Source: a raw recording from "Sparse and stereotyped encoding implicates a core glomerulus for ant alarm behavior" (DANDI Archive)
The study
The authors image odour-evoked calcium responses in the antennal lobe, the brain's first smell centre, of living clonal raider ants (Ooceraea biroi), and ask how alarm pheromones are represented across glomeruli and how alike this is between individuals.

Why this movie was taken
It is one of many recordings in which ants received alarm pheromones, general odorants or paraffin oil (negative control); this ant belongs to the unilateral alarm pheromone set. A worker 91-98 days into adulthood (ObirOrco-QF2, 15xQUAS-GCaMP6s, ie1-DsRed) received 3% 6-methyl-5-hepten-2-one from 2.3 to 7.3 s. GCaMP6s in olfactory sensory neuron axons brightens as calcium rises. Right antennal lobe, two-photon; up is lateral and right anterior, though the picture may be rotated or mirrored. Left panel: fluorescence, dim planes brightened. Right panel: largest dF/F among planes against the first two volumes, black (0% or less) to white (+304%); falls are not shown, and movement or depth drift can cause speckle, patches or bright edges. Maximum projection of 8 of 33 planes (35-140 µm deep, 15 µm apart), so depth is lost. Sideways shifts were cancelled; bleaching was not corrected. 40 volumes, about 1.2 s apart, 0 to 47.18 s; 0.385 µm per pixel.

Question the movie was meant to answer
Does calcium change in the antennal lobe around this odour, and if so where, when and for how long?

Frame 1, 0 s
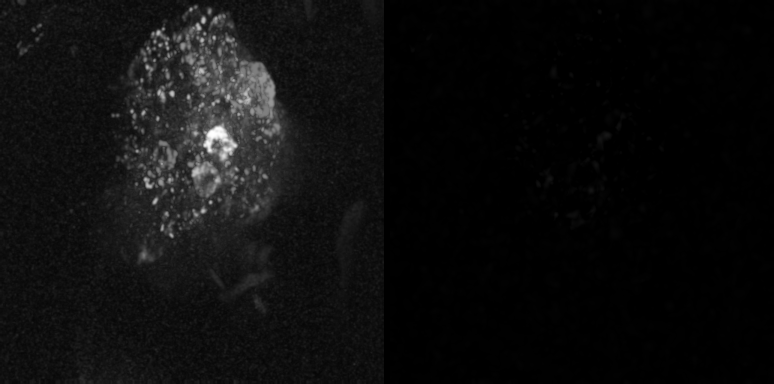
The antennal lobe is at rest, about two seconds before the odour arrives. Olfactory sensory neurons in the antenna send their axons here. In insects generally, neurons carrying the same odorant receptor converge on one glomerulus, where they synapse onto projection neurons and local interneurons, so an odour is represented by which glomeruli become active. Clonal raider ants have about 500 glomeruli. An odorant opens receptor-Orco channels in the antenna, spikes travel down the axons, and calcium enters their terminals. GCaMP6s, driven through Orco, reports that sensory input and not the output of the lobe's own neurons.

The test odour, 6-methyl-5-hepten-2-one, is an alarm pheromone component in other ants. The experiment asks whether it recruits many glomeruli or only a few.

At rest, the axon terminals already show uneven fluorescence: two rounded, glomerulus-sized patches near the middle of the lobe, one much the brighter, and a broader patch at its edge. This could reflect resting calcium, reporter level or axon density. The many small bright grains may be pigment or indicator aggregates. The dF/F map is almost black, as expected because this volume helps define the baseline; its faint flecks are probably noise or slight movement.

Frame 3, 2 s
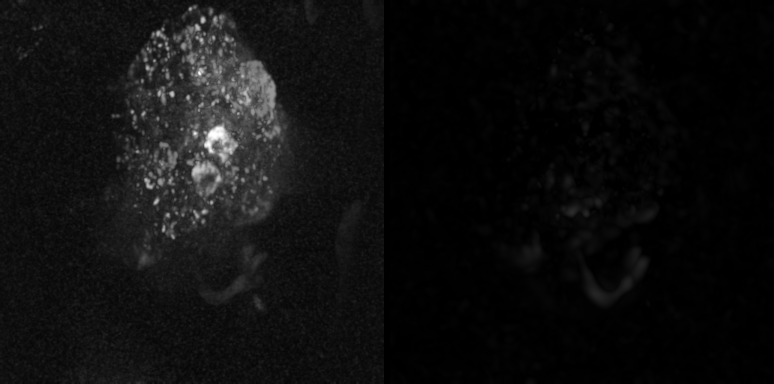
The antennal lobe shows no clear odour response yet, although this volume starts at about the moment the odour is switched on. Vapour must still reach the antenna, and spikes and GCaMP6s add a further short lag, so little axonal calcium signal is expected.

What does change looks more like brain movement than sensory input. A curved, strand-like structure outside the lobe alters its outline and brightens faintly, and the dimmer of the two central glomerulus-sized patches takes on a sharper, ring-like look. Weak dF/F appears at the same time along the nearby end of the lobe and in tissue beyond it. Sensory axons carrying one odour signal would brighten in discrete glomeruli, not reshape a strand outside the lobe. A small depth shift, perhaps from the ant's muscles or haemolymph pulsation, would explain all of this. Faint patches inside the lobe could still include the earliest calcium rise; the next volumes should separate the two.

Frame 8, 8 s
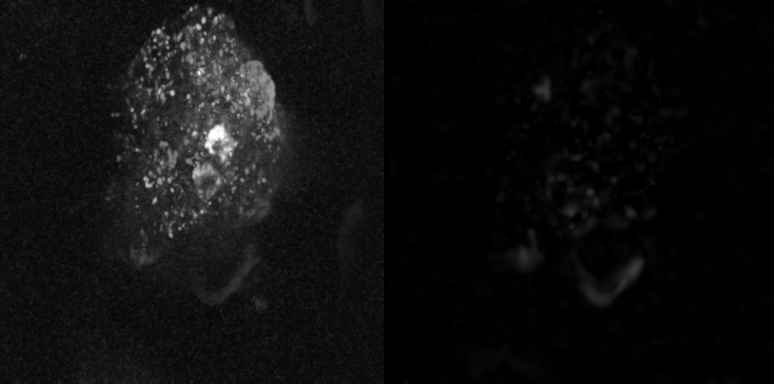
The antennal lobe now shows its best candidate for an odour response: one small patch near its posterior margin, if the stated orientation holds. Its dF/F first stands out between the 4 and 5 s volumes, while the odour is on, doubles by 7 s and peaks near 40% on average at 8 s, just after the odour ends. The patch is about 6 µm across, a compact size that fits axon terminals in one glomerulus, or part of one, admitting calcium as their receptor neurons fire. The two-to-three-second lag probably includes vapour delivery and GCaMP6s rise time, and a peak this late is no surprise, since odour and calcium both take time to build up and clear.

Most of the lobe, including the two central patches bright at rest, shows no comparable rise, so detectable input looks sparse. In this ant, two of its other alarm pheromone odorants also excite only a few of the roughly 500 glomeruli [PMC11265976]. The medial end and the strand outside were already changing at 2 s. They fluctuate and develop edge-like outlines as the strand changes shape, which still favours tissue movement, though a weak response hidden there cannot be excluded. A local depth shift could also explain the posterior patch, but its smooth climb does not follow the strand's fluctuations.

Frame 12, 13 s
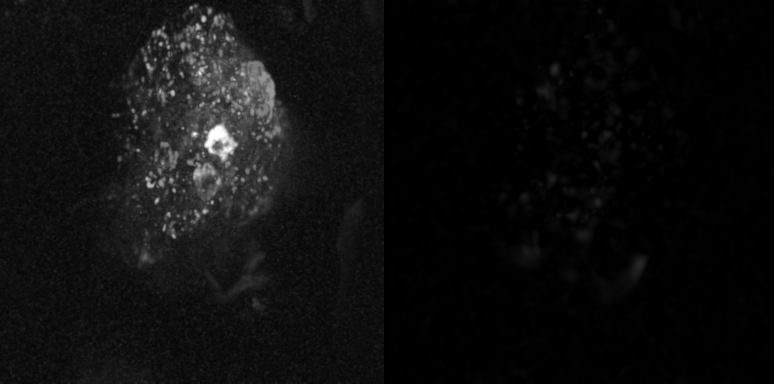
The input to the posterior patch is fading after the odour ends. Its dF/F falls steadily from about 40% at 8 s to roughly half of that at 13 s, some six seconds after odour offset. This is what axon terminals of one receptor neuron type would do as odour leaves the antenna, firing drops, and calcium is pumped out or buffered. GCaMP6s releases calcium slowly, so the true calcium fall is probably somewhat faster. The smooth decay supports a response in one glomerulus or part of one, though a slow drift in depth or bleaching could contribute.

The medial end behaves differently. One small patch there stays up through 12 s, then largely vanishes by 13 s, just as the strand outside the lobe changes from a smooth curve to a forked outline. That shared timing favours movement, but a weak response beneath it remains possible. No new glomerulus clearly joins after odour offset. The dimmer central patch does not rise; the brightest one creeps up to only about 10% dF/F, too little to tell slow calcium entry from a small depth drift.

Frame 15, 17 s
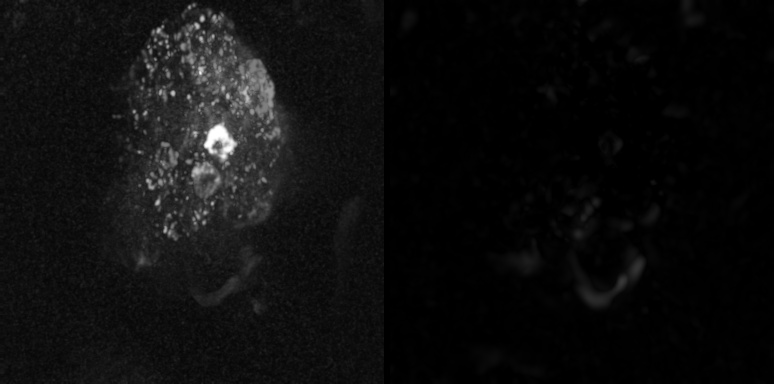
The antennal lobe receives no convincing new odour input here, some ten seconds after odour offset; what the frames mostly show is the brain moving. At 16 s, irregular patches flare among the bright grains in the medial part of the lobe, and they are much weaker by 17 s. In the same volumes, the strand outside the lobe shortens to a single streak and then reappears as a U-shaped band. The brightest central glomerulus-sized patch loses a little of its slight dF/F, and what is left lies mainly in a thin ring around a darker middle. A calcium rise in its axon terminals should brighten the patch itself, whereas a small shift or change in depth would light its edges. The strand lies toward the midline, where the oesophagus passes through the insect brain, so gut or muscle movement is a possible cause.

The posterior patch, still at about 13% dF/F at 15-16 s, is down to about 9% at 17 s, no stronger than these movement signals. Its receptor neurons' input has therefore probably returned close to rest, consistent with a response lasting several seconds beyond the odour rather than sustained firing.

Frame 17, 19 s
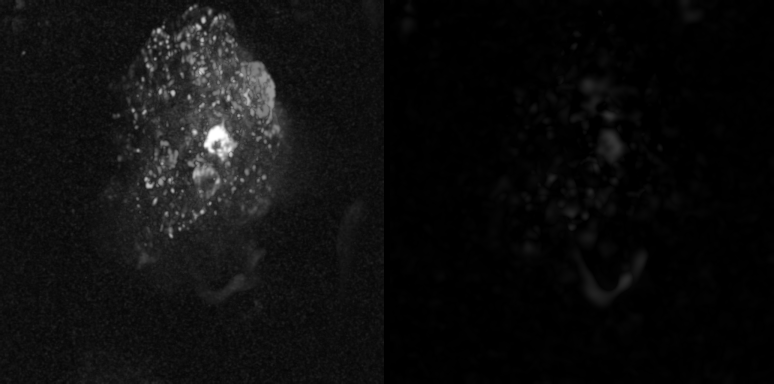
The brightest central glomerulus-sized patch now gains dF/F across its whole area, where it had only a thin ring at 17 s; it doubles at 18 s and doubles again to nearly 40% at 19 s, as large as the posterior patch's average at its peak. A filled patch is what calcium entering axon terminals throughout a glomerulus would give, so the earlier ring argument no longer excludes activity here. Even so, a direct odour response is unlikely: this step comes more than ten seconds after odour offset, and the patch showed no clear rise during the odour.

Brain movement remains the better guess. By 19 s, many scattered grains across the lobe gain faint dF/F together, as a depth shift would cause, while the strand outside breaks up at 18 s and returns as a U. Spontaneous receptor neuron firing remains possible.

The posterior patch can no longer be told apart from this speckle, which fits its sensory input having returned close to rest.

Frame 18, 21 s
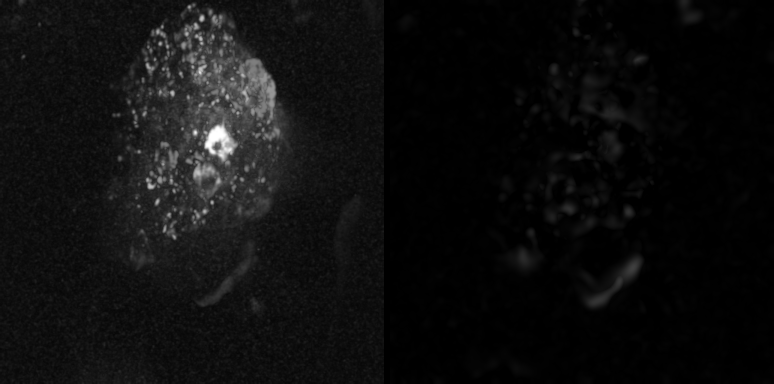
The antennal lobe still shows no convincing new sensory input; movement of the brain or the tissue beside it explains most of what changes some 14 s after odour offset. Between 19 and 21 s the strand outside the lobe turns from a U into a mostly single oblique band. Over the same interval, weak dF/F appears as arcs around the medial grains, as a blurred spot at the posteromedial edge, and as a diffuse band just lateral to the brightest central patch. Axon terminals of one receptor type would fill a glomerulus, whereas these signals trace edges and cross several structures, as a small depth shift would make them do.

The brightest central patch stays in place but loses nearly half of its dF/F and becomes uneven. So large a drop within one volume, as the tissue shifts, fits movement better than terminals clearing calcium, though a pause in spontaneous receptor neuron firing cannot be excluded. The posterior patch that followed the odour does not return.

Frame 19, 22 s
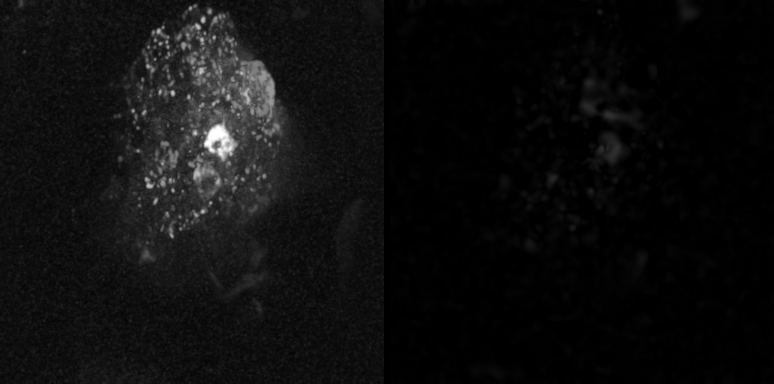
The medial tissue settles while the middle of the antennal lobe does not, so the two probably have at least partly separate causes. In a single volume, the strand outside the lobe dims from a bright oblique band to a faint fork, and its dF/F almost disappears. The arcs around the medial grains and the blurred posteromedial spot fade with it. Losing them together, this fast, fits tissue moving back rather than many axon terminals clearing calcium at once.

The brightest central glomerulus-sized patch regains much of the dF/F it lost at 21 s, to about 33%, while the band just lateral to it holds. Spontaneous receptor neuron firing becomes a little more plausible, but the signal is strongest along the patch's anterior side, and the band matches no single glomerulus, so a slow local depth drift is still at least as likely. The posterior patch stays dark, with no sign of renewed odour input.

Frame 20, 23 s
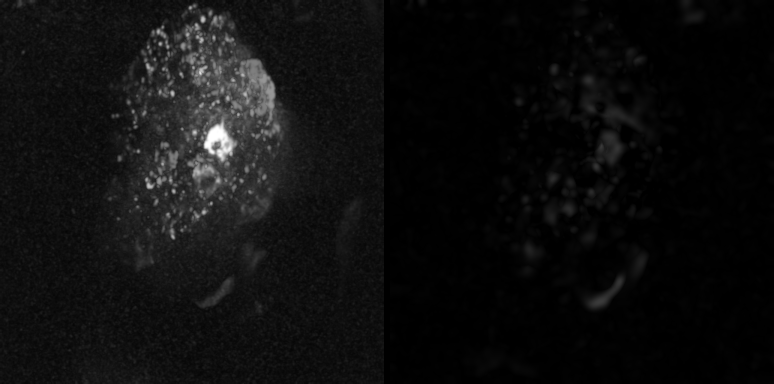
The tissue beside the antennal lobe moves again, undoing the brief settling at 22 s. The strand on the medial side changes from a faint fork to a smooth curved band, and its dF/F returns in the same volume. With it, many grains in the medial half of the lobe gain weak dF/F, and the blurred posteromedial spot reappears. That the strand and these signals have now faded and returned together strengthens the case for one mechanical cause, perhaps gut or muscle movement, over many receptor neuron types firing at once.

The brightest central glomerulus-sized patch keeps its dF/F whether the strand is dim or bright, and now fills more evenly than at 22 s. Sustained calcium in its axon terminals is therefore possible, but the band just lateral to it also persists, still matching no single glomerulus, so slow depth drift could explain both. No compact signal returns at the odour-linked posterior patch, some 16 s after offset.

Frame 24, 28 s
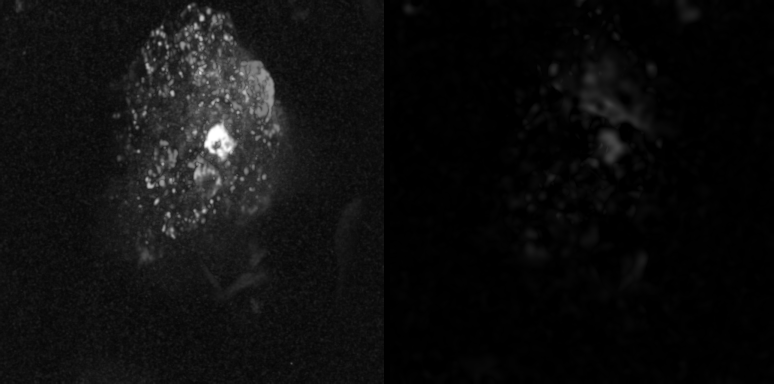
The brightest central glomerulus-sized patch and the tissue just lateral to it now brighten together, slowly, about 20 s after odour offset. The patch's dF/F dips slightly at 24 s, then climbs to 28 s, and the lateral band strengthens and spreads over the same seconds. The medial strand meanwhile swings between a clear U at 24 and 27 s and a faint trace at 25 and 28 s, so its fast movement, probably gut or muscle, does not drive this rise.

Two readings remain. Receptor neurons serving the patch may be firing spontaneously, slowly loading their terminals with calcium. But the band is diffuse, matches no single glomerulus and rises alongside, while the broad patch at the lobe's edge takes on a crisper outline, so slow depth drift seems likelier. Delayed odour input is a poor fit, since this patch stayed quiet during the odour. The odour-linked posterior patch shows no renewed input.

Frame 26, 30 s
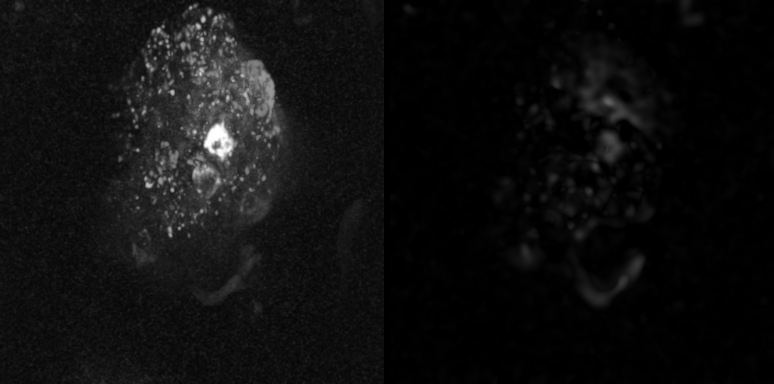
The band lateral to the brightest central glomerulus-sized patch gains more dF/F, while the patch itself ends little higher than before. Both dip at 29 s and rise at 30 s, so they still move together from volume to volume; over the two seconds, though, the band gains about a fifth and the patch almost nothing. By 30 s the band has spread laterally and holds a small brighter spot. If one depth drift drives both, it must act unequally on them, which is possible because they may lie at different depths. Spontaneous calcium entry into axon terminals remains possible, but the band's irregular, streaky form still matches no single glomerulus.

The medial tissue moves again. The strand passes from a faint fork through two separate streaks at 29 s to a U at 30 s, and many medial grains gain dF/F in the same volumes. By 30 s a thin signal also outlines the lobe's medial margin, as shifting tissue would produce. The odour-linked posterior patch shows no distinct return, so nothing here suggests renewed odour input.

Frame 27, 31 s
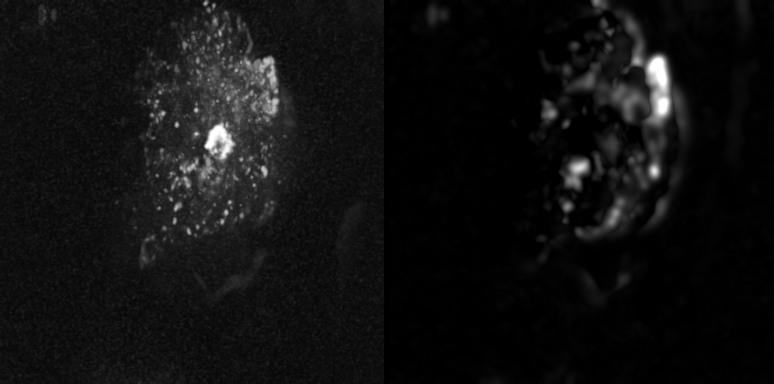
The brain makes its largest movement so far, about 24 s after odour offset, and this swamps any calcium signal. Within one volume the antennal lobe looks narrower, its grains form a different pattern, and the dimmer central glomerulus-sized patch loses its clear outline. The broad patch at the anterior edge turns from smooth to grainy. The strongest dF/F of these two volumes then appears along the anterior margin, with a second, fainter contour outside it. Axon terminals would fill glomeruli rather than trace the lobe's edge, so this is tissue brought into a place or depth it did not occupy at baseline. A muscle contraction in the ant is a likely cause.

The brightest central patch stays in place but loses about a third of its dF/F, mostly from its outer part, and the band lateral to it weakens and breaks up. Their abrupt fall with movement fits depth drift better than spontaneous firing, without proving it. New bright spots farther back cannot be read as renewed odour input.

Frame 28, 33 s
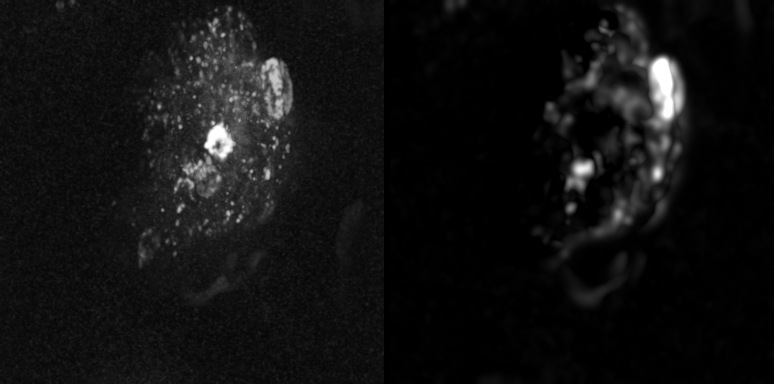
The brain stays displaced after the 31 s jolt and is now farther from its earlier position, and no convincing new odour input appears, about 25 s after offset. The antennal lobe remains narrow, and the anterior patch protrudes a few micrometres beyond its usual outline. Yet the dimmer central glomerulus-sized patch recovers its rounded outline, so its loss at 31 s was displacement rather than a change in its axons. The medial strand also reshapes, and its dF/F strengthens as a U.

The anterior margin keeps its strong dF/F, which broadens and gains a parallel rim. The patch there now looks like an oval with a bright grainy streak inside, probably because another depth of it has moved into view. Real calcium entry into its terminals could be hidden here, but its abrupt start with the jolt argues against that as the main cause.

The brightest central patch keeps its position and ring-like form, and its dF/F falls further, to a little over half its value at 30 s. The bright spots just behind the dimmer patch persist among grains, as they would while the tissue holds its new position.

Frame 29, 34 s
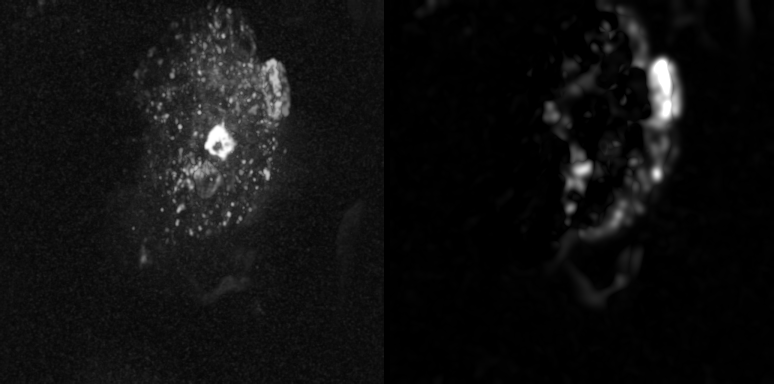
The antennal lobe partly settles after the jolt, but its anterior margin stays displaced, and no convincing new odour input appears some 27 s after offset. The diffuse dF/F just behind the anterior patch, which crossed several glomerulus-sized areas at 33 s, largely disappears within one volume, and the faint outer contour along the anteromedial edge weakens. So broad and quick a loss fits tissue returning toward its baseline depth better than many receptor neuron types clearing calcium together.

The anterior patch keeps its strong dF/F and parallel rim, with a sharp dark boundary behind it. Sustained calcium in its axon terminals could contribute, but the paired edges still favour a shift that has not yet reversed. The spots just behind the dimmer central patch persist and link into a short irregular chain, as displaced grains could. The medial strand reshapes into a V, so movement there continues, while the brightest central patch falls further, to about 20% dF/F.

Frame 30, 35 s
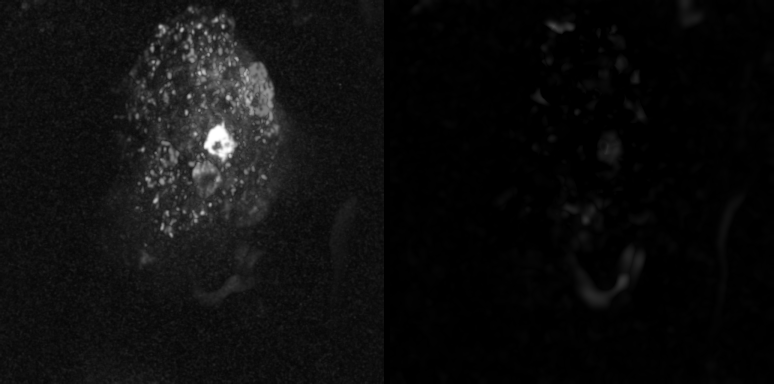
The brain springs back close to its baseline position, about 28 s after odour offset, ending the displacement that began at 31 s. Within one volume the antennal lobe regains its broad outline, the dimmer central glomerulus-sized patch is rounded again, and the anterior patch moves back inward and looks smoother. Its strong dF/F, the parallel rim and the spots behind the dimmer patch nearly all vanish together. GCaMP6s rarely loses so large a signal that fast, and many axon terminals would not clear calcium in step, so these were movement signals that held for about four seconds.

The brightest central patch does not regain its dF/F of 30 s once the lobe is back: it stays near 20-25%, fairly filled and now easier to see because its surroundings are dark. Its dF/F therefore stepped down across the jolt, although its fluorescence in the projection looks about as bright as before. That mismatch suggests that a different depth of the patch now contributes, and leans toward depth drift over spontaneous receptor neuron firing. The medial strand returns to a U, so movement there continues. Faint flecks along the posterior margin do not stand out as renewed odour input.

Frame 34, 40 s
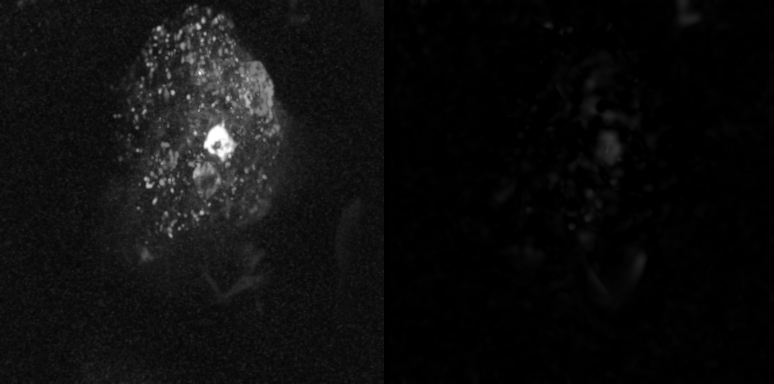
The brightest central glomerulus-sized patch holds its weak dF/F after the jolt, then brightens across most of its area at 40 s, about 33 s after odour offset. Between 35 and 38 s the patch stays raised while the band lateral to it is nearly absent, so the two need not share one cause. This leaves more room for spontaneous receptor neuron firing, with calcium building up in the patch's axon terminals.

Yet the band returns as irregular streaks at 39 s and breaks into arcs reaching farther laterally at 40 s, just as the patch rises. Those arcs fit no single glomerulus and favour a renewed depth shift; one brighter volume cannot exclude it for the patch either.

The medial strand, an oblique band at 36 and 38 s, becomes a U and then a faint V, so its movement does not track the patch. The odour-linked posterior patch shows no distinct return.

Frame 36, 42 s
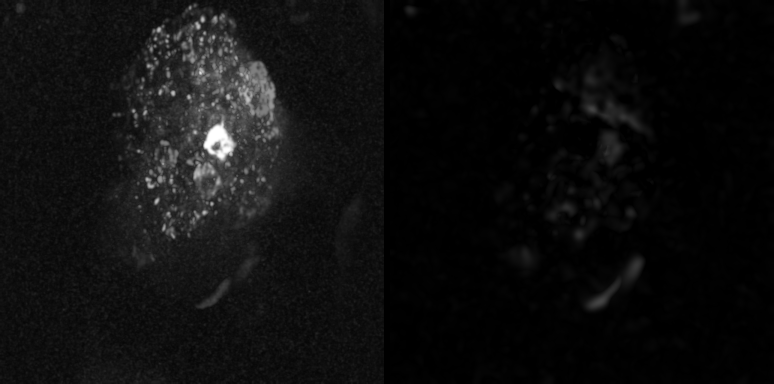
The medial tissue returns to a position it has held before, and no convincing new odour input appears about 35 s after offset. By 41 s the strand outside the antennal lobe has turned from a faint V into an oblique band. Weak dF/F rises in the same volume among the medial grains and at the blurred posteromedial spot, and all three persist at 42 s. This grouping resembles the one at 21 s, so the tissue probably moves between a few recurring positions, as gut or muscle contractions could make it do.

The brightest central glomerulus-sized patch stays almost level, while the band just lateral to it more than doubles its dF/F and becomes an oblique streak reaching anteriorly. This divergence weakens the 40 s suggestion that one depth shift raised both, unless they lie at different depths. Steady calcium in the patch's axon terminals would fit, but so would a depth that has stopped drifting there. The odour-linked posterior patch shows no distinct return.

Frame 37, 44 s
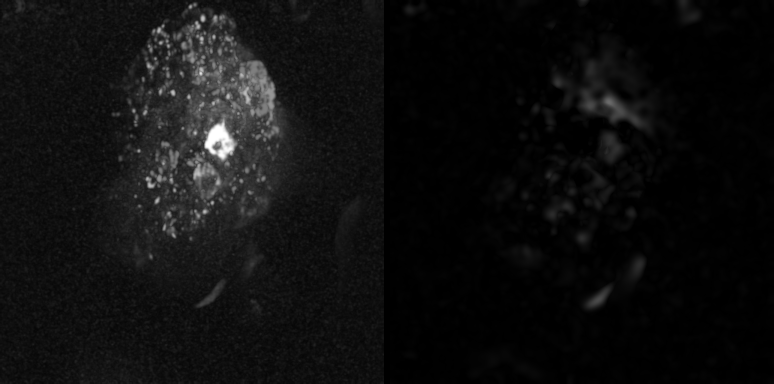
The tissue lateral to the brightest central glomerulus-sized patch gains dF/F quickly, about 36 s after odour offset. Within one volume its oblique streak brightens, gains a small bright spot, and sends a diffuse haze toward the lobe's lateral side. Spontaneous calcium entry into axon terminals could contribute at the spot, but the elongated streak still matches no single glomerulus, and the delay makes an odour response unlikely.

Movement accompanies this rise. The dimmer central patch gains thin, angular dF/F outlines rather than a filled signal, as a slight displacement would produce, and the medial strand separates into two pieces. The medial grains keep their weak dF/F while the blurred posteromedial spot fades, so these signals do not always change together, as the 42 s grouping suggested.

The brightest central patch barely changes, so whatever lifts the streak does not act equally on it. The odour-linked posterior patch shows no distinct return.

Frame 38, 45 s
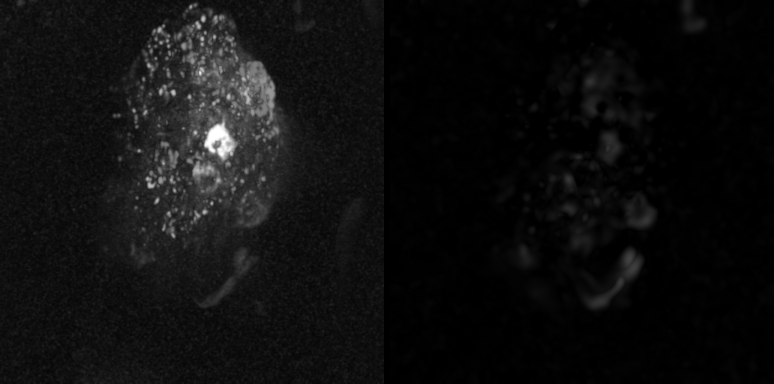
The tissue lateral to the brightest central glomerulus-sized patch loses most of its signal at once, about 38 s after odour offset. Within one volume its streak and small bright spot collapse to a faint haze around a dark grain. So fast a loss, after an equally fast rise, makes the calcium entry I allowed for there at 44 s less likely than a brief shift in depth.

Other tissue moves in the same volume: the medial strand's two pieces join into a forked curve, the angular outlines at the dimmer central patch fade, and the blurred posteromedial spot strengthens. A glomerulus-sized patch at the lobe's anteromedial margin becomes crisper and gains cup-shaped dF/F. Its axon terminals could be admitting calcium, but the uneven rim and the nearby strand's movement favour displacement.

The brightest central patch keeps its filled dF/F throughout, at about a third above baseline, so its cause remains open. The odour-linked posterior patch shows no distinct return.

